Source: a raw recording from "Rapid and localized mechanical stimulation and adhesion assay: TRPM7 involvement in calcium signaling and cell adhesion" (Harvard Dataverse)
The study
The authors vibrate a soft gel beside a cultured human umbilical vein endothelial cell (HUVEC) with a glass probe and record intracellular calcium. One series varies the gel coating to alter adhesion; another compares siRNA against the ion channel TRPM7 with non-targeting siRNA.

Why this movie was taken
It is one of many single-field recordings in the coating series, not chosen for what it shows. The 20 kPa polyacrylamide gel has 5% of the normal fibronectin and no crosslinker ("Low Fn", read from the file label); no siRNA; 37 °C. Left: DIC. Right: same field, YPet/ECFP ratio of the Cameleon calcium sensor (higher = more calcium), log colour scale: blue ≤1.5, cyan 2.0, green 2.7, yellow 3.7, red ≥5. Brightness follows sensor fluorescence; colour in dim areas is unreliable. Widefield 40x; about 0.4 µm per pixel (inferred). 18 unevenly spaced frames, at 0, 30, 60, 90, 120, 199, 203, 210 s, then every 10 s to 290, then 320 and 350 s. One stimulus falls between frames 5 and 6: imaging paused while the probe was set about 6 µm from the cell edge, vibrated briefly (about 207 Hz) and lifted. The vibration is not filmed and the probe position is not logged. Fluorescence was smoothed and background-subtracted, without bleach or drift correction.

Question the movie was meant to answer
Does the calcium ratio of a cell on this coating differ before and after the stimulus, and if so where and when?

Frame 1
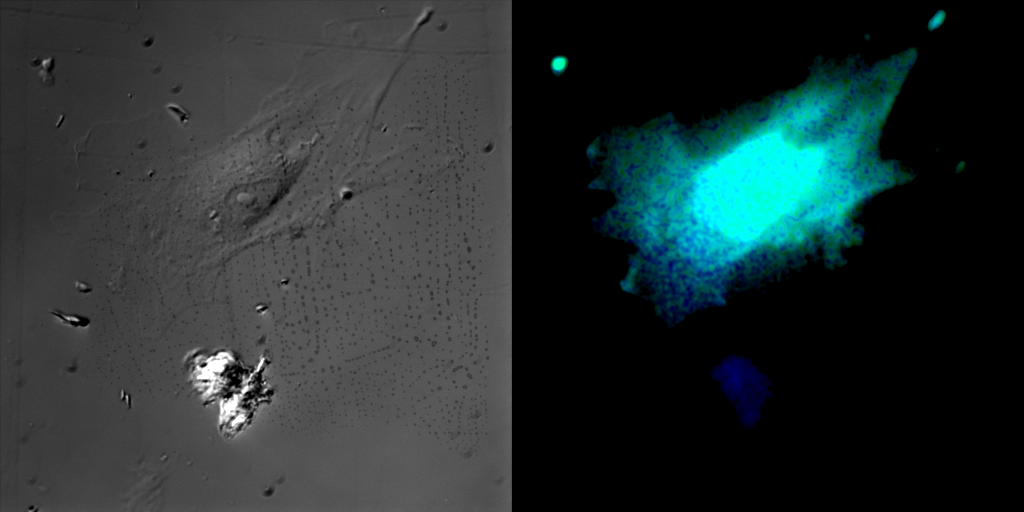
A single human endothelial cell lies spread on a soft gel, and the experiment asks whether shaking that gel raises its calcium. Endothelial cells normally keep cytosolic calcium near 100 nM by pumping it out across the plasma membrane and into the ER. Mechanical force can break that balance: gel strain pulls on integrins bound to fibronectin, the cytoskeleton carries the load, and stretch-sensitive channels, possibly including TRPM7, may admit calcium, which ER release can amplify. Here sparse, uncrosslinked fibronectin should weaken that grip. The Cameleon reports calcium because calcium-bound calmodulin wraps its partner peptide and increases energy transfer from ECFP to YPet.

The cell is nevertheless well attached, with a broad, thin lamella, pointed corners and a long, thin process ending in a knob, perhaps a trailing tail still anchored to the gel. DIC shows an intact nucleus with a prominent nucleolus. Calcium appears to be at rest: the ratio is near 2 around the nucleus and over most of the lamella, with no hot spot or wave. The central brightness reflects more sensor in the thick region around the nucleus, not more calcium. Fine mottling at the thin margin is noise, but the corner opposite the process averages about 1.8, lower than equally dim margin elsewhere. Stray light from low-ratio debris beside it could explain that as well as lower calcium, so this corner is best compared with itself. One frame cannot exclude slow spontaneous oscillations.

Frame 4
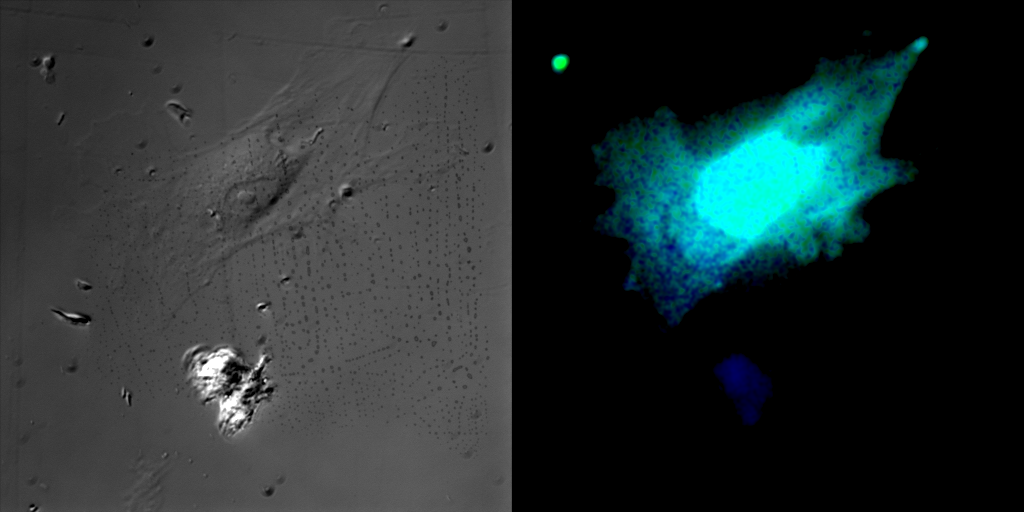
The cell is pulling in its margin at two places before any stimulus, while its calcium stays at rest. The knob of the long process slides about 13 µm toward the body over four frames (0-90 s on the acquisition schedule), with a smaller first step and about 5 µm in each of the next two, so the tip is not firmly anchored. Passive recoil of a snapped tail should start fast and then slow; this late-quickening retraction fits better with actomyosin contraction dragging in a tip whose integrin bonds are giving way, probably helped by the sparse fibronectin.

At the opposite corner of the cell, a small projection on the flank also gives way, and the flank draws in by roughly 4-7 µm until its edge is nearly straight. This one starts fast and slows, as expected if a contact let go and the edge recoiled to a new balance with its remaining adhesions. Neither myosin nor adhesions are visible here, so both readings are inference.

The ratio holds near 2 in the body and knob and near 1.8 in that corner, so both retractions proceed without a detectable calcium rise. Brief transients between frames or tiny local signals could be missed. The nucleus and main body stay put, so this is remodelling of the margin, and later retraction at either site cannot be credited to the probe alone.

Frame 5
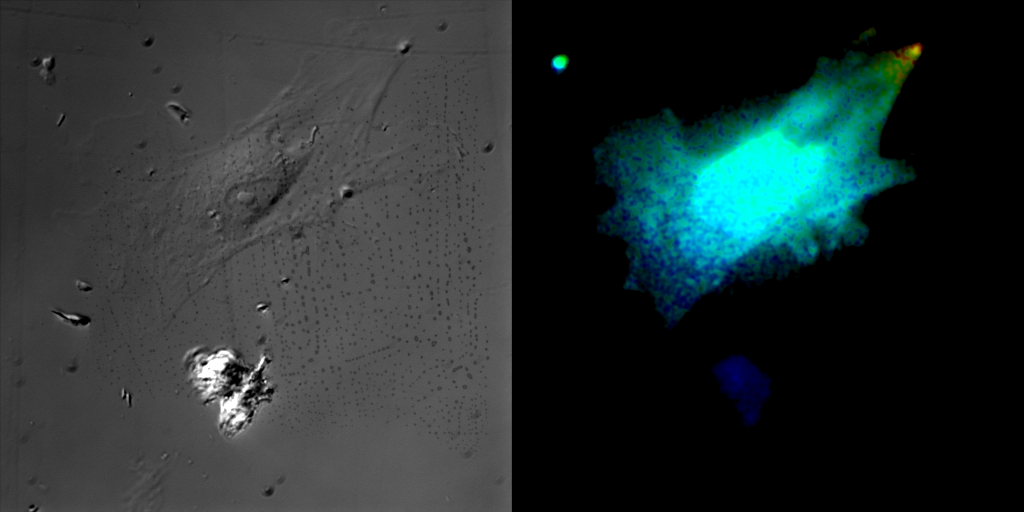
The cell raises calcium locally in its retracting process, and it does so before the probe arrives: this is the last pre-stimulus frame (120 s on the acquisition schedule). The tip ratio climbs from about 2 to roughly 4 or more, then falls off over some 20 µm of adjoining lamella, while the perinuclear cytoplasm stays near 2. That gradient suggests calcium entering or being released near the tip, with buffers and pumps confining it. The dim margin's extreme values are uncertain, and movement between channel exposures could distort them, but would not readily explain the broad gradient.

The tip moves only about 3-4 µm more. Because retraction began before any detected rise, contraction may have tensed the membrane and opened stretch-sensitive channels, as proposed for stuck trailing edges in keratocytes. The calcium could then promote myosin activity or calpain-driven detachment. ER release or a small membrane tear remain possible. The pre-stimulus baseline is therefore no longer quiet here, so a later rise at this tip cannot simply be credited to vibration.

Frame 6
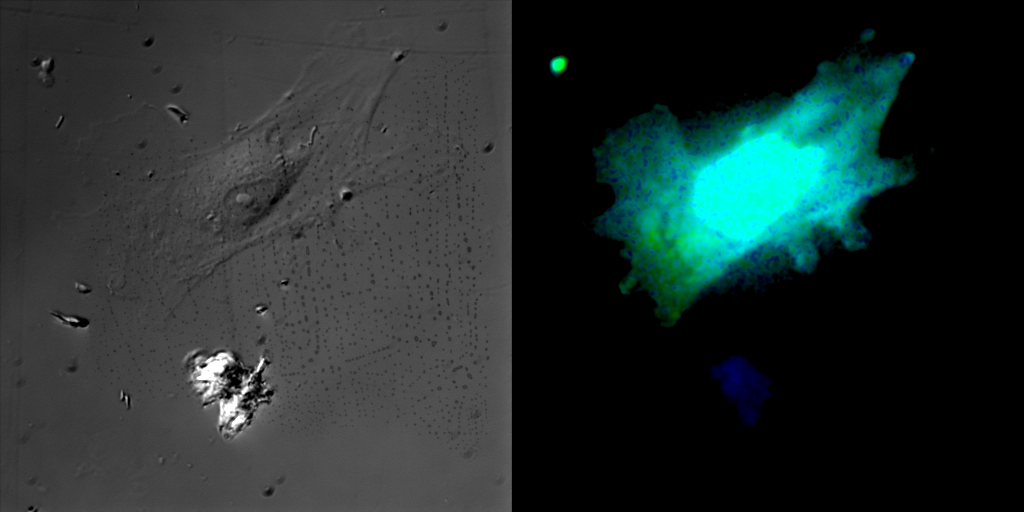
The cell now raises calcium in the corner opposite its retracting process, in this first frame after the vibration (199 s on the acquisition schedule). There the thin lamella climbs from about 1.8 to about 2.3 on average and 2.6 at the outer tip, fading over some 30-40 µm toward the nucleus, while the perinuclear ratio stays at 2.05. Such a gradient suggests calcium entry near that edge, perhaps through stretch-activated channels where gel strain was largest, with buffers and pumps limiting its spread; local ER release is also possible. In earlier work, HUVECs on fully coated gels usually answered this kind of vibration across the whole cell, needing external calcium, and emptying the ER left mostly local responses (PMC3203865). Whether the probe stood beside this corner is unknown.

The earlier tip signal has returned to about 2, so the cell cleared it during the 79 s gap. That argues against a lasting membrane tear. The tip has advanced only about 4 µm, so retraction slowed.

The new site and timing fit a response to vibration. But this cell had already produced a local rise unprompted at one retracting margin, and this corner's flank was also withdrawing beforehand and has moved in another 1-2 µm, so internal contraction or coincidence remains possible. The peak may also have been missed.

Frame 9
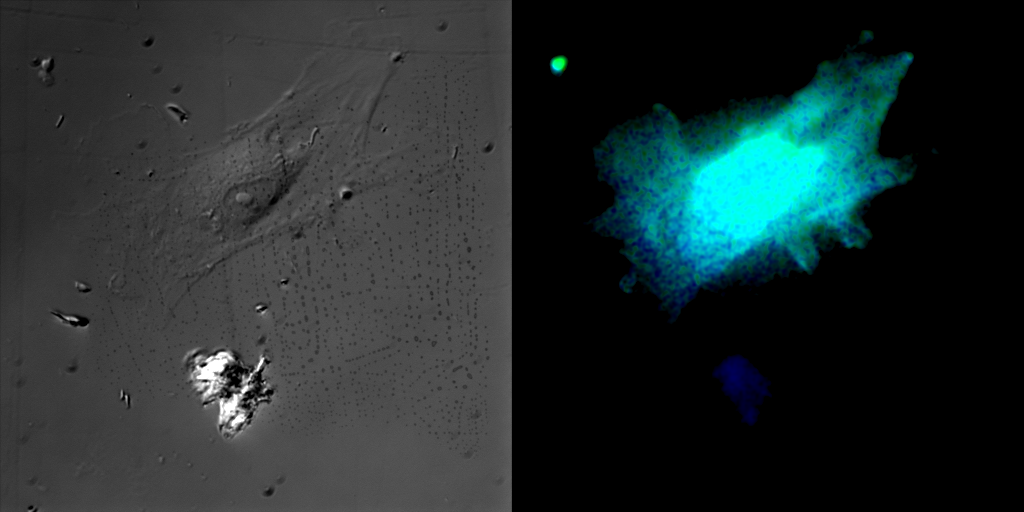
The cell clears the calcium from its corner within about 20 s, so whatever let it in has closed or weakened and removal now dominates. On the acquisition schedule (199 to 220 s), the corner ratio falls from about 2.3 to 2.1 within 4 s and to 1.9 by 210 s, when about four-fifths of the rise is gone, and by 220 s it is back at its pre-stimulus 1.8. The outermost tip falls fastest at first, while a patch nearer the nucleus lingers. That fits the thin margin's high membrane-to-volume ratio, where plasma-membrane pumps empty little cytoplasm quickly, probably helped by ER uptake and inward diffusion. The perinuclear ratio stays near 2, and no wave crosses the cell.

Such fast decay implies a recent rise, perhaps with a higher unrecorded peak, which strengthens the link to vibration without proving it, and argues against a lasting tear. The retracting tip has nearly stalled, moving under 1 µm. The flank of the corner draws in by about another 1 µm, mostly in the first few seconds, and then halts. Calcium could have aided that last step through myosin or by loosening adhesions, but the flank was already withdrawing before the stimulus, so the movie does not show that the signal caused it.

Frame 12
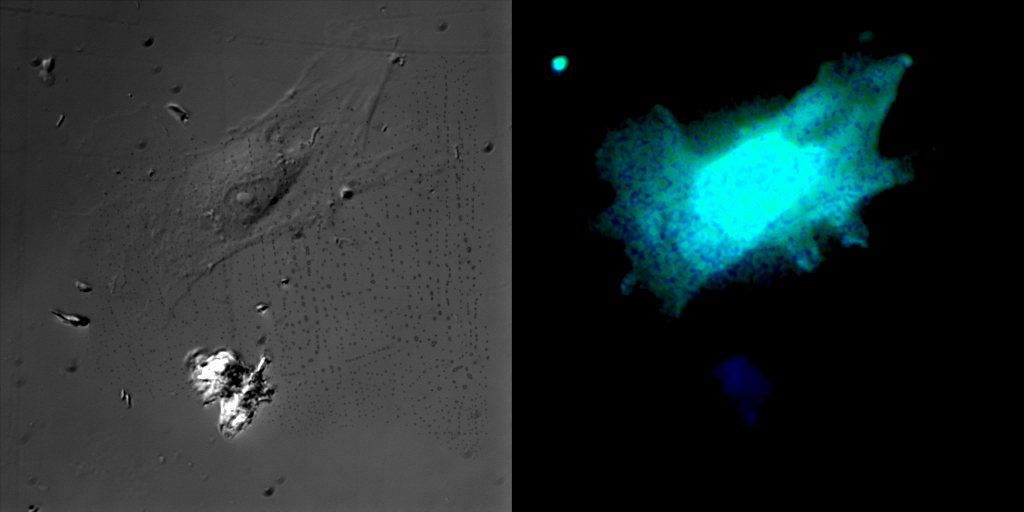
The corner that responded after the vibration makes a small second calcium rise, while the rest of the cell stays at rest. Over 220-250 s on the acquisition schedule, its ratio sits at its pre-stimulus 1.8 for two frames and then climbs to about 1.95 on average at 240 and 250 s, reaching roughly 2.15 at the outer tip. The rise is confined to that outer part, in an area of about 65 µm², roughly a tenth of the first response, and equally dim lamella elsewhere shows no such rise. Noise shared by all dim regions is therefore an unlikely cause, although the change itself is weak.

Because the corner had first returned to rest, this looks like renewed entry or release rather than the tail of the first signal. Tension at the remaining adhesions may briefly open stretch-sensitive channels: in fibroblasts, myosin-driven traction alone evokes local Piezo1 calcium flickers near force-bearing adhesions, although those are much smaller and briefer (PMC6685976). A lasting effect of the vibration on the same membrane is equally possible.

The perinuclear ratio stays near 2 and no wave appears, so the corner's signal recruits no detectable ER release across the cell. The retracting tip creeps only about 1 µm further without renewed calcium, and the cell otherwise holds its spread outline.

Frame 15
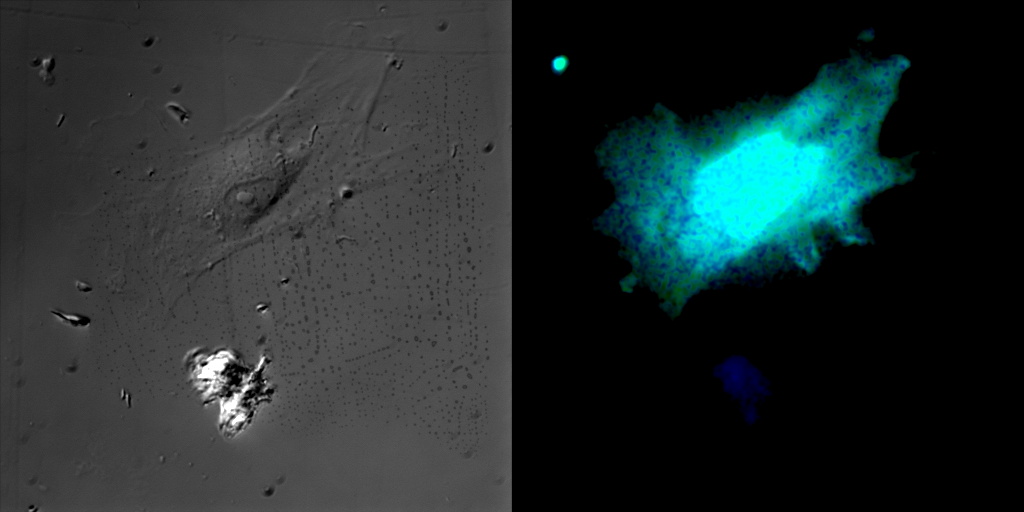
The same corner lets its small second rise subside and then produces a third, larger one, so its calcium has become intermittent. Over 250-280 s on the acquisition schedule, the ratio falls from about 1.95 back to its resting 1.8 at 260 and 270 s, then jumps within one 10 s interval to about 2.05 on average and 2.3 at the outer tip. The third rise covers about 150 µm² and fades inward over roughly 20 µm. It is smaller than the first signal after the vibration but larger than the second, while equally dim margin elsewhere stays steady.

The repeated return to rest between rises argues for entry or release that switches on and off, with pumps clearing the thin cytoplasm each time, rather than a slow drift in leak. Tension-gated channels at a yielding adhesion would behave this way, as would small bursts of local ER release; neither is reported here. The corner produced nothing similar in the five frames before the stimulus, but those were 30 s apart and could have missed events this brief.

The perinuclear cytoplasm holds near 2, with no spread or wave. The flank of the corner stays where it is, so these rises have no visible contractile consequence. The process tip continues its slow creep, about 1.4 µm over the interval, at low calcium.

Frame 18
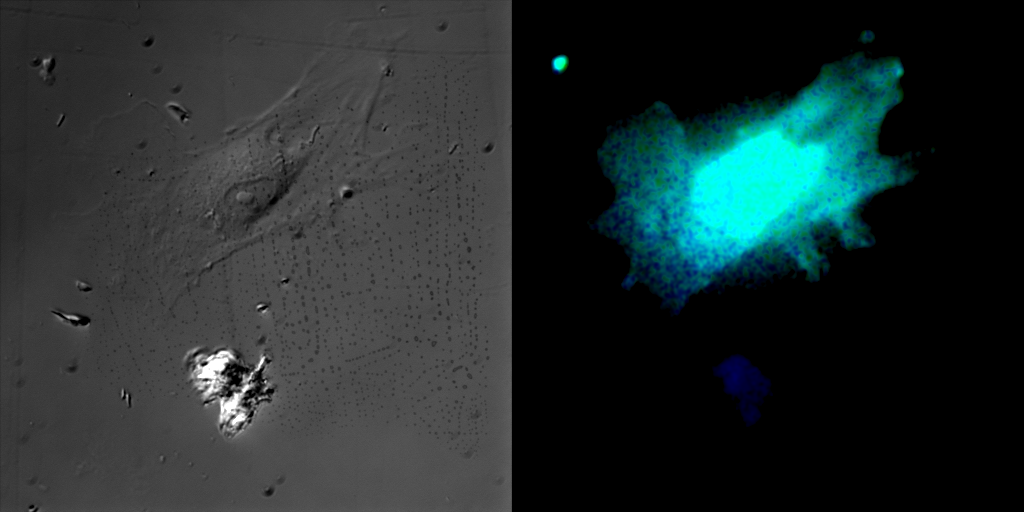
The cell ends the recording at resting calcium, its last corner signal having faded. On the acquisition schedule (280-350 s), the corner's ratio holds at about 2.05 at 290 s, still near 2.3 at the outer tip, and is back at its pre-stimulus 1.8 by 320 and 350 s. This rise therefore lasted at least 10 s and under 50 s. The perinuclear ratio shifts only slightly around 2, with no wave, so the lamella again cleared its calcium before the signal could travel.

The process tip creeps inward by another 3 µm at about the same slow rate as before, roughly 0.05 µm/s, and becomes blunter. A bulge a few micrometres wide appears on the cell edge beside it in the last two frames, perhaps a small ruffle or bleb as slack membrane gathers. Neither change comes with a clear calcium rise, so the remaining actomyosin tension probably suffices as weak adhesions yield.

Overall, the clearest post-stimulus change was confined to one corner and gone by 220 s, followed there by two weaker rises. The unprompted earlier tip signal keeps its mechanical origin unproven.

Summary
This endothelial cell keeps cytosolic calcium low by pumping it out across the plasma membrane and into the ER, so local entry or release can produce a brief, confined signal. Times follow the acquisition schedule. The ratio began near 2 through most of the cell and near 1.8 in one thin corner. From 0 to 90 s the cell drew the knob of its long process inward by about 13 µm, probably by actomyosin contraction against weak adhesions. The flank of the opposite corner drew in by roughly 4-7 µm at the same time. Neither came with a detected calcium rise. At 120 s, before the stimulus, calcium rose in the process tip to a ratio of about 4, fading over some 20-30 µm of lamella. By 199 s, the first frame after vibration, the tip had recovered and the opposite corner had risen to about 2.3, and 2.6 at its edge. That corner returned to 1.8 by 220 s, then rose weakly at 240-250 s and more clearly at 280-290 s, resting in between and afterwards. The perinuclear cytoplasm stayed near 2, with no wave. The tip kept creeping inward to 350 s.

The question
The movie answers partly. Calcium differed after the stimulus in one corner, opposite the retracting process: its ratio was about 1.8 before (0-120 s), 2.3 at 199 s, 2.1 at 203 s, 1.9 at 210 s and 1.8 at 220 s. Smaller rises followed there, to about 1.95 at 240-250 s and 2.05 at 280-290 s, while equally dim margin elsewhere stayed steady. The perinuclear region changed little. Timing and rapid decay fit a response to vibration. In four companion recordings (two on this coating, one fully coated, one uncoated), calcium also rose in the first frames after the stimulus, with no comparable rise before it. But the peak was probably missed in the 79 s gap, the probe position is unknown, and the unprompted tip rise at 120 s shows that this cell signals without stimulation. One cell cannot show what this coating does, or whether TRPM7 is involved.

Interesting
First, both signalling sites were margins already being pulled in. The tip's calcium rose only after retraction had begun, and the corner's flank was withdrawing before the vibration. Contraction may open stretch-sensitive channels there, as traction does for Piezo1 in fibroblasts (PMC6685976). I am confident of the order, but unsure of the cause. Faster imaging with ML-7, GsMTx4 or calcium-free medium, beside unstimulated controls, would test this.

Second, the signals stayed local while the perinuclear ratio held near 2, although HUVECs on fully coated gels usually respond to vibration across the whole cell (PMC3203865). Thin lamella may clear calcium before it can trigger ER release, or sparse fibronectin may transmit too little force. Confinement is moderately certain, given the sampling gaps. Inhibiting plasma-membrane pumps or SERCA separately, with an ER marker, would test how it arises.

Third, the responding corner signalled repeatedly, with two weaker rises about 40 s apart. Its membrane or adhesions may have been left unstable by the vibration, or it may have flickered beforehand unnoticed, since frames were then 30 s apart. Imaging the corner every second before and after a stimulus, with an adhesion marker, would distinguish these.

